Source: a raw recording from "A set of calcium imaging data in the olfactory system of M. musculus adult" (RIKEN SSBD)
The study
The authors use two-photon GCaMP imaging in living adult mice to record sensory neurons, their axon terminals in olfactory bulb glomeruli, and mitral/tufted cells, comparing activity during nasal airflow (natural breathing, artificial sniffing or continuous flow) and during odors at several dilutions.

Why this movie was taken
It is one trial of a series pairing benzaldehyde or valeraldehyde with periodic or continuous airflow. Here the label indicates valeraldehyde 1:100 with continuous airflow in place of sniff pulses; the odor itself may be pulsed. The target is mitral/tufted cells, probably their dendrites in glomeruli (inferred). GCaMP variant and genotype are not recorded. Both panels show the same 509 x 24 µm strip, 0.66 µm per pixel. Top (gray): fluorescence. Bottom: dF/F against the mean of 47-52 s: black no change; red, yellow, white increasing rises (+30, +80, +150% or more); blue, cyan falls (-25, -50%). Frames are 0.106 s apart, each the mean of 3 scans, covering 47.0-68.8 s of a 76 s recording. Stimulus times are not recorded; odor onset near 54 s is inferred from other trials in the series. The dF/F is blurred (4 µm), with no offset, motion or bleaching correction. No structures are labelled.

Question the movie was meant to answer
Does fluorescence in this strip change around the presumed odor time under continuous airflow and, if so, where, when and in which direction?

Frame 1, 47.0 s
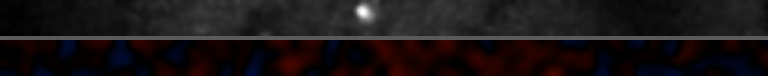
The strip crosses the olfactory bulb of a living mouse, where sensory axons expressing the same odorant receptor converge on a glomerulus and release glutamate onto mitral and tufted cell dendrites. Those dendrites depolarise, calcium enters through voltage-gated channels and NMDA receptors, and GCaMP brightens as it binds calcium. Periglomerular and granule cells return GABA, so from other work an odor can excite some glomeruli while suppressing neighbours. Sensory neurons can also respond to the mechanical force of airflow; holding the flow continuous removes the sniff rhythm that normally packages input, and the trial asks how valeraldehyde is then represented.

At this moment, seconds before the presumed odor, the network appears to be at rest. The tissue has a dim, diffuse signal, probably neuropil with low resting calcium, without clear glomerular borders. One compact body about 10 µm across is far brighter, yet shows no clear departure from its own baseline; it could be a small cell body with high GCaMP or resting calcium, a dendrite seen end-on, or autofluorescent material. The weak, patchy rises, commonest around the middle, and scattered dips are small enough to be noise or slight spontaneous activity, and no glomerulus-sized domain is clearly active.

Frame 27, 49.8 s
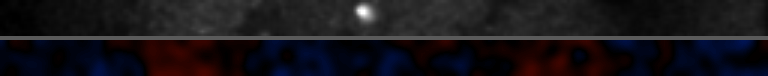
The bulb network is still at rest, with no sustained calcium change before the presumed odor. Small rises and dips come and go: much of the strip sits slightly below baseline around 48.0-48.4 s, the middle stretch slightly above at 48.8 s, and the pattern is mixed again by 49.3 s. The central rises noted earlier did not persist, which weakens any reading of them as a local active domain.

The somewhat brighter neuropil to one side of the compact body, roughly the width of a glomerulus, is weakly raised again now, but it has switched between rise and dip within about half a second. Its dendrites could be receiving brief spontaneous or airflow-driven input, but noise in dim tissue or slight brain movement with breathing or heartbeat would look the same. The compact body keeps its brightness and shape, so it shows no sign of a firing burst.

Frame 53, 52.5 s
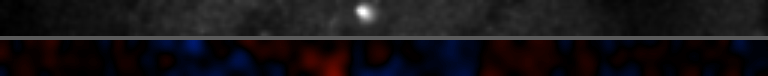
The mitral/tufted network remains at rest under steady airflow, with no glomerulus-sized domain holding a calcium change. The brighter neuropil discussed earlier lost its weak rise by 50.2 s, fell slightly below baseline across about 80 µm at 51.6 s, was mildly raised at 52.1 s and is partly lowered again now. That dip is too brief to be read as sustained inhibition. Its glomerular width could reflect shared synaptic input, but a small shift in focus with breathing or heartbeat would also move a whole patch together, as could noise in dim tissue.

The far end beyond the compact body behaved the same way, rising at 51.6 s and reversing by 52.1 s. A small patch of neuropil beside the compact body is now raised more clearly, after a weaker rise nearby at 52.1 s; whether it persists will decide if it is dendritic activity. The compact body itself stays steady. These swings set the background that any odor response must exceed.

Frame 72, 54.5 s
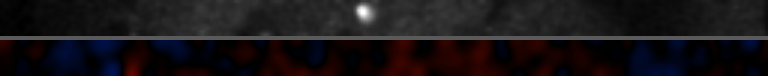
The network shows no clear odor response yet, although the presumed onset at about 54 s has just passed. Odorant must still reach the epithelium, and receptor transduction through cAMP is known to take a hundred milliseconds or more, so a short silence would be expected even with effective valeraldehyde.

The patch beside the compact body had faded by 52.8 s, rose weakly at 53.1 s and was below baseline by 53.9 s, which argues against sustained dendritic activity. At 53.9 s the neuropil on that side, including the brighter region, dipped together, but the dip weakened by 54.2 s and is now broken up; it is too brief to call inhibition, and motion or noise could explain it.

The neuropil just across the compact body is the one place to watch: it has stayed mostly slightly raised since 53.6 s. This could be weak dendritic calcium entry, but it began before the presumed onset and is no stronger than earlier fluctuations. The compact body stays steady.

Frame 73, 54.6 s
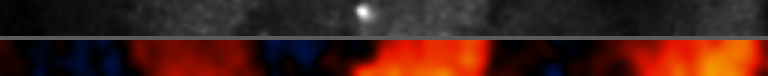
Valeraldehyde has probably now reached the bulb: within about a tenth of a second, three separate stretches of neuropil, two of them about 70-80 µm wide and the third cut off by the end of the strip, gain calcium together. These are the dimensions of glomeruli. The far-end domain rises most, to roughly 50% in its outer half and 30% in its inner part, although it was near or below baseline one frame earlier. The domain just across the compact body rises almost as much, to nearly 40%, and the brighter neuropil on the other side only to about 15%.

The neuropil between them stays near baseline or slightly low, which argues against motion or a global brightness change. Such sharp borders fit mitral/tufted dendrites sharing input from one receptor type within each glomerulus, with the unequal rises probably reflecting different receptor affinities or inhibition. The synchrony suggests a common arrival of sensory input, though mechanical drive cannot be excluded without the stimulus record. The compact body shows no matching rise, so it is probably not part of the responding dendrites.

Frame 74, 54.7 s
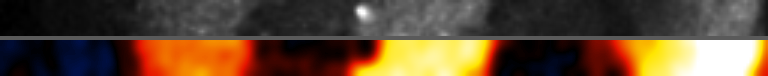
The three glomerulus-sized domains are still taking up calcium: in one more tenth of a second each rises steeply again, in unchanged rank order. The far-end domain now reaches about 150% or more in its outer half, the one across the compact body reaches roughly 110%, and the brighter neuropil on the other side climbs from about 15% to nearly 50%.

Their borders barely move, and the tissue between stays near baseline, so activity grows within each domain instead of spreading. This fits glutamate from convergent sensory axons continuing to depolarise a glomerulus's own mitral/tufted dendrites, probably with dendritic glutamate release amplifying it; GCaMP's lag also stretches the rise. The far-end domain is graded, perhaps two adjoining glomeruli or one cut obliquely. The near end is only slightly below baseline, so inhibition is not shown. The compact body still does not join in.

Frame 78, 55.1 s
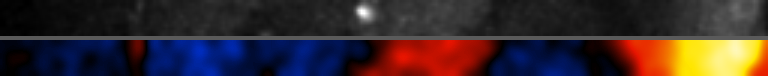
The glomeruli fall from their first calcium peak in staggered order. The brighter neuropil, the weakest responder, peaks first, near 54.7 s, and drops from almost 50% to slightly below baseline by 55.0 s and about 13% below now. The domain beside the compact body peaks near 54.8 s, then falls from about 120% to 25%. The far end holds its maximum until about 54.9 s and still exceeds 100% in its outer half.

Input to each glomerulus has therefore probably weakened, with calcium extrusion and GCaMP unbinding setting part of the decay. GABA from periglomerular cells could be curtailing transmitter release and dendritic firing, with weakly driven glomeruli silenced first; a brief odor pulse would also end the rise, and calcium would then fall in all three together.

The dip in the first domain is about twice its largest pre-odor dip, and the unresponsive neuropil on either side of that domain falls below its own earlier range too, by 5-9%. This fits suppression of resting mitral/tufted activity by neighbouring excitation, though its duration is still to be seen. A strip about 7-10 µm wide at that domain's outer border stays slightly raised, possibly a separate process. The compact body remains uninvolved.

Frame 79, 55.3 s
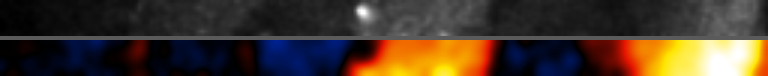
The two strongest glomerular domains are taking up calcium again, so the first rise was one beat and not the whole response. Dendrites in the domain beside the compact body climb from about 25% to 60%, higher along one edge, and the far end returns to about 150% in a patch of its outer half. Their borders are nearly those of the first rise, so the same mitral/tufted ensembles are probably being re-excited.

The new upswing begins about 0.6 s after the first. Under steady airflow, that could reflect a second odor pulse, residual breathing, or rhythmic firing generated within the bulb; one repeat cannot decide.

The weakest responder turns upward on the same beat, from about 13% below baseline to baseline, but has not risen above rest. It probably receives the renewed input too, while local GABA or low receptor affinity limits it. The unresponsive neuropil between this domain and the compact body stays about 9% below baseline through the upswing, lower than at any time before the odor, which is what inhibition from active neighbours would look like. The compact body is unchanged, arguing against motion.

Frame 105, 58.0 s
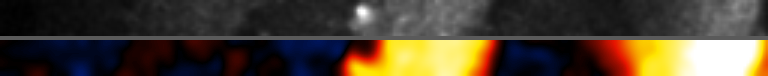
The odor-driven glomeruli now beat together at a strict 0.6 s rhythm. The domain beside the compact body peaks near 55.5, 56.0, 56.65, 57.3 and 57.8 s, each time close to 150% and higher than its first peak, and falls to about 35-40% between; it is now descending from the latest peak. The far end beats in step but empties less. No such rhythm existed before the odor, so residual breathing or airflow alone is an unlikely pacemaker. Pulsed odor is the best reading: in other work mitral and tufted cells follow odor fluctuations from 2 Hz to at least 20 Hz (PMC9145232). The larger later peaks argue against simple receptor adaptation or transmitter depletion.

The weak glomerulus rejoins on these beats, but by only about 10-15% after its first rise of nearly 50%, so early GABA or adaptation may cut its input. The unresponsive neuropil at the near end dips by about 5% in time with the beats, and that before the compact body stays low for most of them, supporting weak lateral inhibition.

A small cell or thick dendrite, under 10 µm across, brightens at the compact body's border, gaining calcium over successive beats. The compact body itself shows little change.

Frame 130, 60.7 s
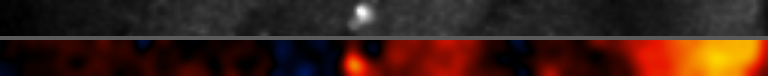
The two strongly driven glomeruli beat four more times on the same 0.6 s schedule, near 58.45, 59.1, 59.6 and 60.25 s, then lose much of their calcium. Dendrites in the domain beside the compact body reach about 150% at each peak and fall to 30-45% between; now they are at about 16%, lower than any trough so far. The far end is in step but retains about 65% in its outer half. Ten peaks since 54.8 s, evenly spaced and shared by separate glomeruli, point to a common external pacemaker, most likely odor pulses. Their heights hardly decline, so the sensory input adapts little over six seconds.

The fall may mark odor offset, because the signal is still dropping where the next rise should begin. The weak glomerulus fades to only about 5% or less at the shared peaks.

The small cell at the compact body's border has climbed to 60-75% over the train and still holds about 45%, so it integrates over beats and clears calcium more slowly than the glomerulus. In other work most odor-responsive juxtaglomerular cells lie within 20 µm of their glomerulus (PMC3578271).

The near end, low at each beat, is now slightly above baseline, consistent with inhibition lifting.

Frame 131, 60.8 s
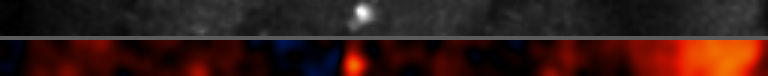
The glomerulus beside the compact body has almost shut down, because the next beat has not come. Its dendritic calcium drops from about 16% to within 5% of baseline in a tenth of a second, the first time it has come this low since the response began. On the 0.6 s schedule the domain should be near a new peak about now. The far end falls too, from about 65% to 45% in its outer half, still the highest activity in the strip. Excitatory drive has therefore probably ended in both, with the far end's larger calcium load still clearing; a second missed beat would make odor offset firm.

The small cell at the compact body's border barely changes at about 40%, so its decay is separate from that domain's.

The near-end neuropil, which was low during the beats, is now about 6% above rest, more than in any frame before the odor. That looks like rebound as inhibition lifts and shows the fall is not a global dimming. The weak glomerulus is also raised by about 6%. Neuropil before the compact body remains only marginally low.

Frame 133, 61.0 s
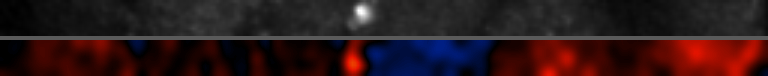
The glomerulus beside the compact body passes from silent to below rest. Its dendritic signal dips first in patches at 60.9 s, then across nearly the whole 70-75 µm domain by 61.0 s, by about 9%. The dip keeps the borders of the earlier excitation while tissue on both sides stays above baseline, so bleaching or a global dimming is unlikely. It is already about twice the largest dip this domain showed before the odor. Local GABA, or hyperpolarisation after strong firing, may be pushing mitral/tufted calcium below its resting level; persistence would strengthen this.

The far end roughly halves again, to about 20% in its outer half, without undershooting, as expected if its larger load is still clearing. The small cell at the compact body's border decays more slowly, to about 30%. Between the two domains, neuropil about 50 µm wide rises by about 11%, with patches near 30%, and the near end stays about 7% above rest, so not everything is shutting down. Neuropil before the compact body is back at or just above baseline, as expected if inhibition there ended with its neighbour's excitation.

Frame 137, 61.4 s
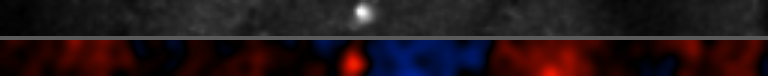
The glomerulus beside the compact body stays below rest: its mitral/tufted dendrites hold a dip of roughly 8-12% in all five frames from 61.0 to 61.4 s, with borders that scarcely move. Before the odor this domain never averaged more than about 5% below baseline, so the dip supports post-excitatory suppression, probably from local GABA or hyperpolarisation after strong firing. The tissue has drifted sideways by less than 1 µm, too little to darken a whole domain; a focus change would not be expected to follow its borders.

The far end keeps clearing calcium, falling below 10%. With two beats of the 0.6 s rhythm now missed in both domains, odor offset is the firm reading.

The neuropil between them stays raised by about 11-13% on average, with patches near 30%, across some 55 µm, right against the suppressed domain. It may be a late-responding glomerulus or one released from inhibition; in other work some juxtaglomerular cells respond specifically to odor offset (PMC3578271). The small cell at the compact body's border still holds near 30%, in keeping with slow calcium clearance or continued firing.

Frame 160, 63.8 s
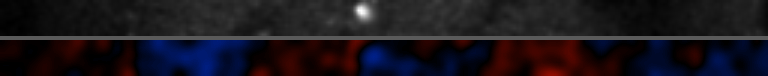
The odor-driven ensembles stay quiet: neither strong glomerulus beats again through 63.8 s, after about five missed 0.6 s cycles, so the odor drive has ended. The far end finishes clearing calcium and settles patchily at or slightly below baseline.

The domain beside the compact body recovers toward rest, averaging only about 3% low after 62 s, so its post-excitatory suppression was real but largely over within about a second. The weak glomerulus now sinks instead, by about 3% on average from 62.5 s and about 8% now, across some 75 µm. This could reflect delayed GABA inhibition or reduced tonic input, although slow focus drift could also dim this brighter neuropil.

Between the strong domains, neuropil holds about 10% above baseline, peaking near 15% at 63.2 s, so its rise outlasts the odor by three seconds.

The small cell at the compact body's border fades smoothly to about 10%, with a time constant near 2 s, about ten times slower than the neighbouring glomerulus; slow clearance or lingering activity fits. The compact body's remaining raised edge and opposite dip are different: they fit a sideways tissue shift of about 0.8 µm.

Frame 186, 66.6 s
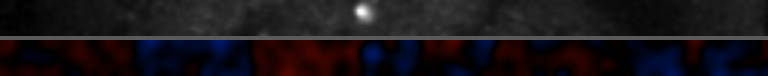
The bulb network stays in its post-odor state: neither strong glomerulus beats again through 66.6 s, some 6 s after the last large peak. Dendrites in the domain beside the compact body return to patchy fluctuation around baseline, leaving no lasting suppression there, while the far end stays slightly low.

The weak glomerulus does not hold its deepest dip but remains about 3-4% low on average, so a small reduction in tonic input persists, or focus has drifted slightly. The neuropil between it and the compact body, low during the odor, now averages about 5-6% above baseline. Rebound from inhibition is possible. The tissue remains displaced by roughly 0.7 µm, which accounts for the compact body's dip on one side and raised opposite edge but would change whole domains by less than 2%; a focus change could still contribute.

Between the strong domains, the rise weakens from about 9% to 7% on average, nearly vanishing at 65.6 s and returning at 66.2 s. Fluctuating weak activity, fading slowly after the odor, fits this better than a fixed change in the tissue.

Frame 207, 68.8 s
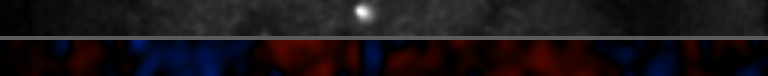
The strongly driven glomeruli stay quiet to the end, more than 8 s after their last large peak. The domain beside the compact body and the far end only flicker near baseline.

Neuropil between them keeps its weak, fluctuating rise: it climbs from about 2% to 11% across some 50 µm at 66.9 s, then wavers between about 3 and 8%, with no surge like those during the odor. A third glomerulus receiving weak spontaneous or airflow-driven input after the odor is plausible; brief focus changes remain possible. The compact body's paired rise and dip, a sign of slight displacement, persists throughout.

The weak glomerulus is still about 4% low across much of its width; reduced tonic input, inhibition or drift could each contribute. Neuropil before the compact body drifts back toward baseline.

Overall, the clear response around the presumed odor was ten evenly spaced beats of excitation, 0.6 s apart, in two glomerular domains from 54.6 to about 60.7 s despite steady airflow. The brief undershoot of the domain beside the compact body at 61.0-61.4 s also stands clear of the baseline; the later dips are too small and slow to establish inhibition.

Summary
In a glomerulus, sensory axons expressing one odorant receptor excite mitral/tufted dendrites, and GCaMP reports the resulting calcium entry. From 47.0 to 54.5 s the network was at rest, without rhythm. At 54.6 s three glomerulus-sized domains gained calcium together: strongly at the far end and beside the compact body, weakly in the brighter neuropil on its other side. They rose within fixed borders, as expected if each receives its own convergent input. The strong pair then beat in step, with ten peaks 0.60 s apart from 54.8 to 60.25 s, reaching about 150% or more. The weak domain answered the first beat with nearly 50% and later ones with 15% or less. Neuropil at the near end dipped by about 5% in time with the beats. A small cell or dendrite at the compact body's border gained calcium over successive beats and lost it slowly afterwards. The eleventh beat never came. The domain beside the compact body undershot by 8-12% at 61.0-61.4 s, and neither strong domain rose again by 68.8 s, probably because the odor had ended. The compact body showed no clear response of its own.

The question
Yes: fluorescence changes at the presumed odor time. Two domains, about 70-80 µm wide where fully in view, rise and fall ten times from 54.6 to about 60.7 s, and a third responds mainly to the first beat. The 54.5 and 54.6 s frames bracket the onset, 58.0 s falls within the train, and 60.8-61.0 s shows the first missed beat. The main direction is upward; smaller downward changes also exceed the pre-odor range, in flanking neuropil during the beats and in the domain beside the compact body after them. A tissue drift of about 0.8 µm is too small to produce them. A repeat trial shows the same timing and map, and benzaldehyde under continuous flow recruits a different map in the same strip, so odor identity matters and airflow or valve force alone is unlikely. In a benzaldehyde trial with periodic airflow, a 0.6 s rhythm runs before the odor; here it is absent until the odor, so continuous flow removed the resting rhythm. Without stimulus times or a blank-air trial, the pacing by odor pulses stays an inference.

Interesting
1. Mitral/tufted dendrites follow a 0.6 s rhythm under steady airflow. Its period, its sharp start and stop, and its recurrence in the repeat point to odor pulses; mitral/tufted cells are known to follow odor fluctuations from 2 Hz to at least 20 Hz (PMC9145232). Confidence is high in the rhythm, moderate in the cause. Odor-valve records and unpulsed odor would test it.

2. The weak glomerulus responds mainly to the first beat, whereas the strong pair sustains all ten. Early GABA, or adaptation in its sensory neurons, could cut its input. Confidence is high in the pattern, which the repeat shows in milder form, and low in the mechanism. Imaging its sensory terminals, with local GABA-receptor block, would test this.

3. The domain beside the compact body undershoots within its excitatory borders while neuropil between the strong domains rises by about 11% after the odor; the repeat shows both. This could be post-excitatory suppression beside a late-responding or disinhibited glomerulus. Confidence is moderate in the changes, low in the mechanism, because focus drift remains possible. Blank-air controls and a calcium-independent reference label would help.

